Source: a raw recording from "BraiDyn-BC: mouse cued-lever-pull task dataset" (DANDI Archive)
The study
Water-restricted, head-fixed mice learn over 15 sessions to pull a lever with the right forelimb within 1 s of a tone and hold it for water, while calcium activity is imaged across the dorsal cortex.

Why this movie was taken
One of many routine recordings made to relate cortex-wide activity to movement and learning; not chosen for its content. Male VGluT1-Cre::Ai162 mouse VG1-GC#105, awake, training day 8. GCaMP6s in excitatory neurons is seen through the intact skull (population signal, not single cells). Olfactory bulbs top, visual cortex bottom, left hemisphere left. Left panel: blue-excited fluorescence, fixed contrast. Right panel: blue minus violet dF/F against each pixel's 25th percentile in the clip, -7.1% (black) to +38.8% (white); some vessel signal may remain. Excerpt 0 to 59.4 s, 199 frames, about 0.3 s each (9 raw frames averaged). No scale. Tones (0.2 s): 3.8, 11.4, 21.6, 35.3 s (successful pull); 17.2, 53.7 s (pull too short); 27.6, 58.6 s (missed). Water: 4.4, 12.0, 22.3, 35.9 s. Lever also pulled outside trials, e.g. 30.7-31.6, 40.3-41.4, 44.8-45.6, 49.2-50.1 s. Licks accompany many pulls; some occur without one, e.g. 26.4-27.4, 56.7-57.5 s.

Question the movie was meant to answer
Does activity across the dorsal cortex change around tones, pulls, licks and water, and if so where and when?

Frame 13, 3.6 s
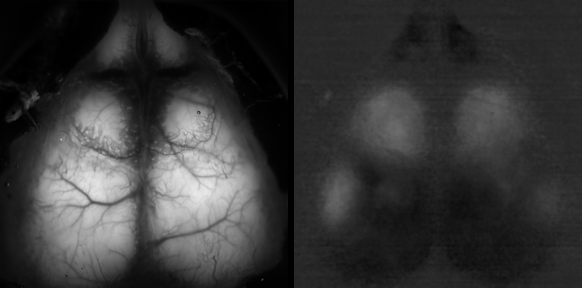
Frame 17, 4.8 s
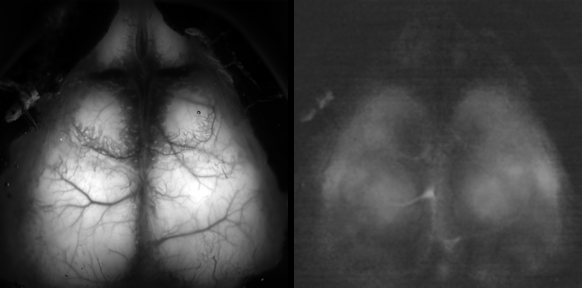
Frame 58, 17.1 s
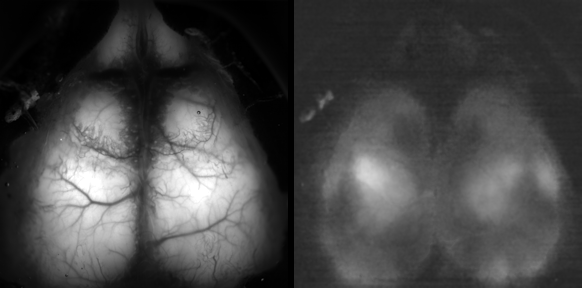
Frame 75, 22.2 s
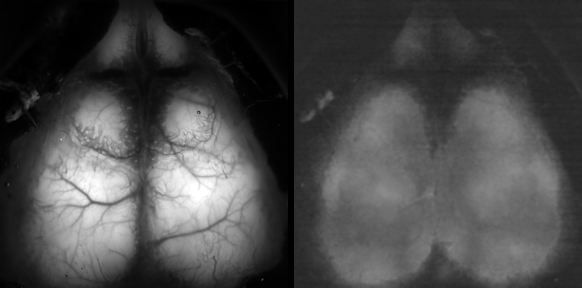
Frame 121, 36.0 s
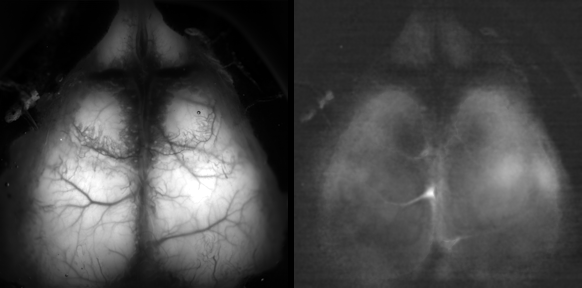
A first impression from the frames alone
Two kinds of frontal episode: one joined by retrosplenial cortex around action, one with retrosplenial cortex silent. Seen: at 11.7, 21.9, 35.4, 40.5 and 44.1 s frontal activity is accompanied by a midline retrosplenial strip, sometimes while limb somatosensory cortex is still dark. These frames fall near or just before pulls. At 3.3-3.6, 20.1 and 33.9 s frontal cortex is active, but retrosplenial cortex is at or below reference and no lever pull is under way; 33.9 s leads to no pull or lick. 30.3 s is intermediate, with a near-reference midline shortly before a pull. Earlier notes also put medial frontal and retrosplenial activity before the licks at 26.4 s. Inference: retrosplenial recruitment could mark frontal events that become an action, while frontal-plus-lateral bursts without it could be face or whisker events or unfulfilled preparation. Midline blood signal could imitate part of the strip, but its wedge shape extends beyond the vessels.

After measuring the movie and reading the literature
Midline strip accompanies action but does not forecast it
In mice pulling a lever for water, the front of the cortex sometimes lights up with the retrosplenial cortex at the back midline and sometimes without it, but in these short clips both kinds of burst are about equally likely to be followed by a pull or lick.

The tests this finding most needs (30 Hz frames, the separate violet channel, face video and a whole session) could not be run. The test that could be run came out against it. Among 32 frontal onsets in stillness, in four task movies, a pull or lick followed within 1 s in 6 of 17 with retrosplenial cortex (RSC) rising and 7 of 15 without (p 0.72); in the main movie it was 1 of 3 and 5 of 7. Within-movie AUC for RSC rise was 0.52.

What is seen is sound. At 3.3, 20.7 and 33.9 s frontal cortex rose 9-14% with RSC at or below reference. At 26.1 s RSC rose to 4.8% with limb cortex at -2.3%, drawing a midline wedge before licks. The implied violet signal did not rise then, though vessels do brighten at 36.0 s. One cited frame, 44.1 s, is at reference. RSC rise varies as a continuum rather than two clear groups.

Three of five cited RSC-positive frames are already in pulls if labels mark frame starts. RSC-low frontal frames lead directly to pulls at 30.7, 40.3 and 49.2 s. In GC#99, frontal-plus-RSC events at 18.3 and 35.1 s had no action for 2.7 and 1.2 s.

RSC does engage with action: after the frontal onset it rose further in 12 of 13 events followed by action and 6 of 19 not followed. That window usually includes the action, so this shows accompaniment. I first read this as a general frontal-then-RSC sequence; counting refuted that. RSC was later in 28 of 47 bouts (p 0.24): 20 of 26 in the two sessions of GC#105, 5 of 9 in GC#99, 3 of 12 in GC#54. Under anaesthesia, four frontolateral-only and two RSC-only episodes occurred outside stimuli, so the separation does not require action.

Evidence for the reader's idea remains. Shifting frames 0.3 s earlier gives AUC 0.68-0.76 and 27 of 38 against 6 of 15 (p 0.06), but may count action frames as preparation; at -0.15 s it vanishes. Averaging to 0.3 s, slow GCaMP6s decay and the within-clip percentile baseline can change timing and what counts as silent; a 59 s excerpt invites selective examples. They cannot easily create opposite frontal and posterior signals in one frame.

The source paper already reports brief MOs and pupil-like RSPagl activity around pulls; PMC9671502 tests pre-pull decoding by area. My explanation, separable ordinary networks with RSC engaged by the action, is inference at about 55%. Arousal, face movement and mechanism are untested. The claim covers these clips only.

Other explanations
1. RSC recruitment forecasts action: about 7%. Against: 6/17 joined v 7/15 silent; within-movie AUC at nominal timing 0.52 for RSC rise (p 0.95), 0.35 level (p 0.25), 0.58 RSC minus limb (p 0.63); frontal-plus-RSC events without prompt action in GC#99 at 18.3 s (next action 2.7 s) and 35.1 s (1.2 s). For: with frames assigned 0.3 s earlier, AUC for RSC rise is 0.68-0.76 (p 0.01-0.04), level up to 0.77 (p 0.01), and counts are 27 of 38 joined v 6 of 15 silent (p 0.06); at 0.3 s later one of six settings gives 0.84 (p 0.02). The earlier shift can admit the action's own frames, and at -0.15 s the counts show no difference (10/21 v 6/15, p 0.74). RSC minus limb before bouts exceeds circular shifts in 4 of 4 task movies (p <=0.037), but not in the resting movie (p 0.77), and largely reflects low limb signal. 2. Unrecorded whisker, face or posture movement makes the frontal-lateral bursts: about 25%; lateral cortex joins at 3.3 and 33.9 s (8.7, 11.6); untestable here. 3. Midline blood signal makes most of the strip: about 7% (a check mainly against). 4. Slow indicator decay or 0.3 s averaging blurs one event type into apparent classes: about 6%; it could alter order and strip timing, but not easily the simultaneous opposite signs at 33.9 s.

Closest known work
Nearest: PMC12307678 (passages opened), same dataset, pull-aligned MOs brief and RSPagl pupil-like; what differs is only single-event frontal bursts with and without RSC. PMC9671502 (passages opened): cortex-wide calcium before self-initiated lever pulls, decoded by area including retrosplenial; limb generally most informative, then motor; no two-class frontal event. PMC12871110 (passages opened, preprint): recurrent widefield motifs including retrosplenial and motor patterns, and pre-movement correlation; different task. PMC13313688 (passages opened): RSC first to show context discrimination of a whisker stimulus; stimulus-driven. PMC10120783 (passages opened, preprint): anterior M2 activation in spontaneous locomotion, few retrosplenial connectivity changes. PMC7332290 (passages opened): midline and lateral barrel activation after rewarded go-trials. Left as new: no established result, only a descriptive single-event example.

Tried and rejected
General frontal-first, RSC-later sequence: came out 28 of 47, p 0.24, so narrowed to one mouse. Pooled AUCs below 0.5 set aside because the resting mouse dominates no-action events; replaced by within-movie tests. Two discrete classes: not favoured by the mixture fit, though BIC difference is small. RSC-minus-limb rise before bouts: not accepted as forecast. Day-2 movie: frontal rise lags recorded pulls, so its timing is doubtful. Global-signal-removed maps: RSC to medial frontal -0.18 to 0.17, which does not support a midline frontal-retrosplenial network, although raw correlations are 0.72-0.94; the -0.69 with frontolateral cortex under anaesthesia is inflated by global removal (raw +0.37). Not run: full frame rate, separate violet channel, face video and whole session, none available in the decoded movies.

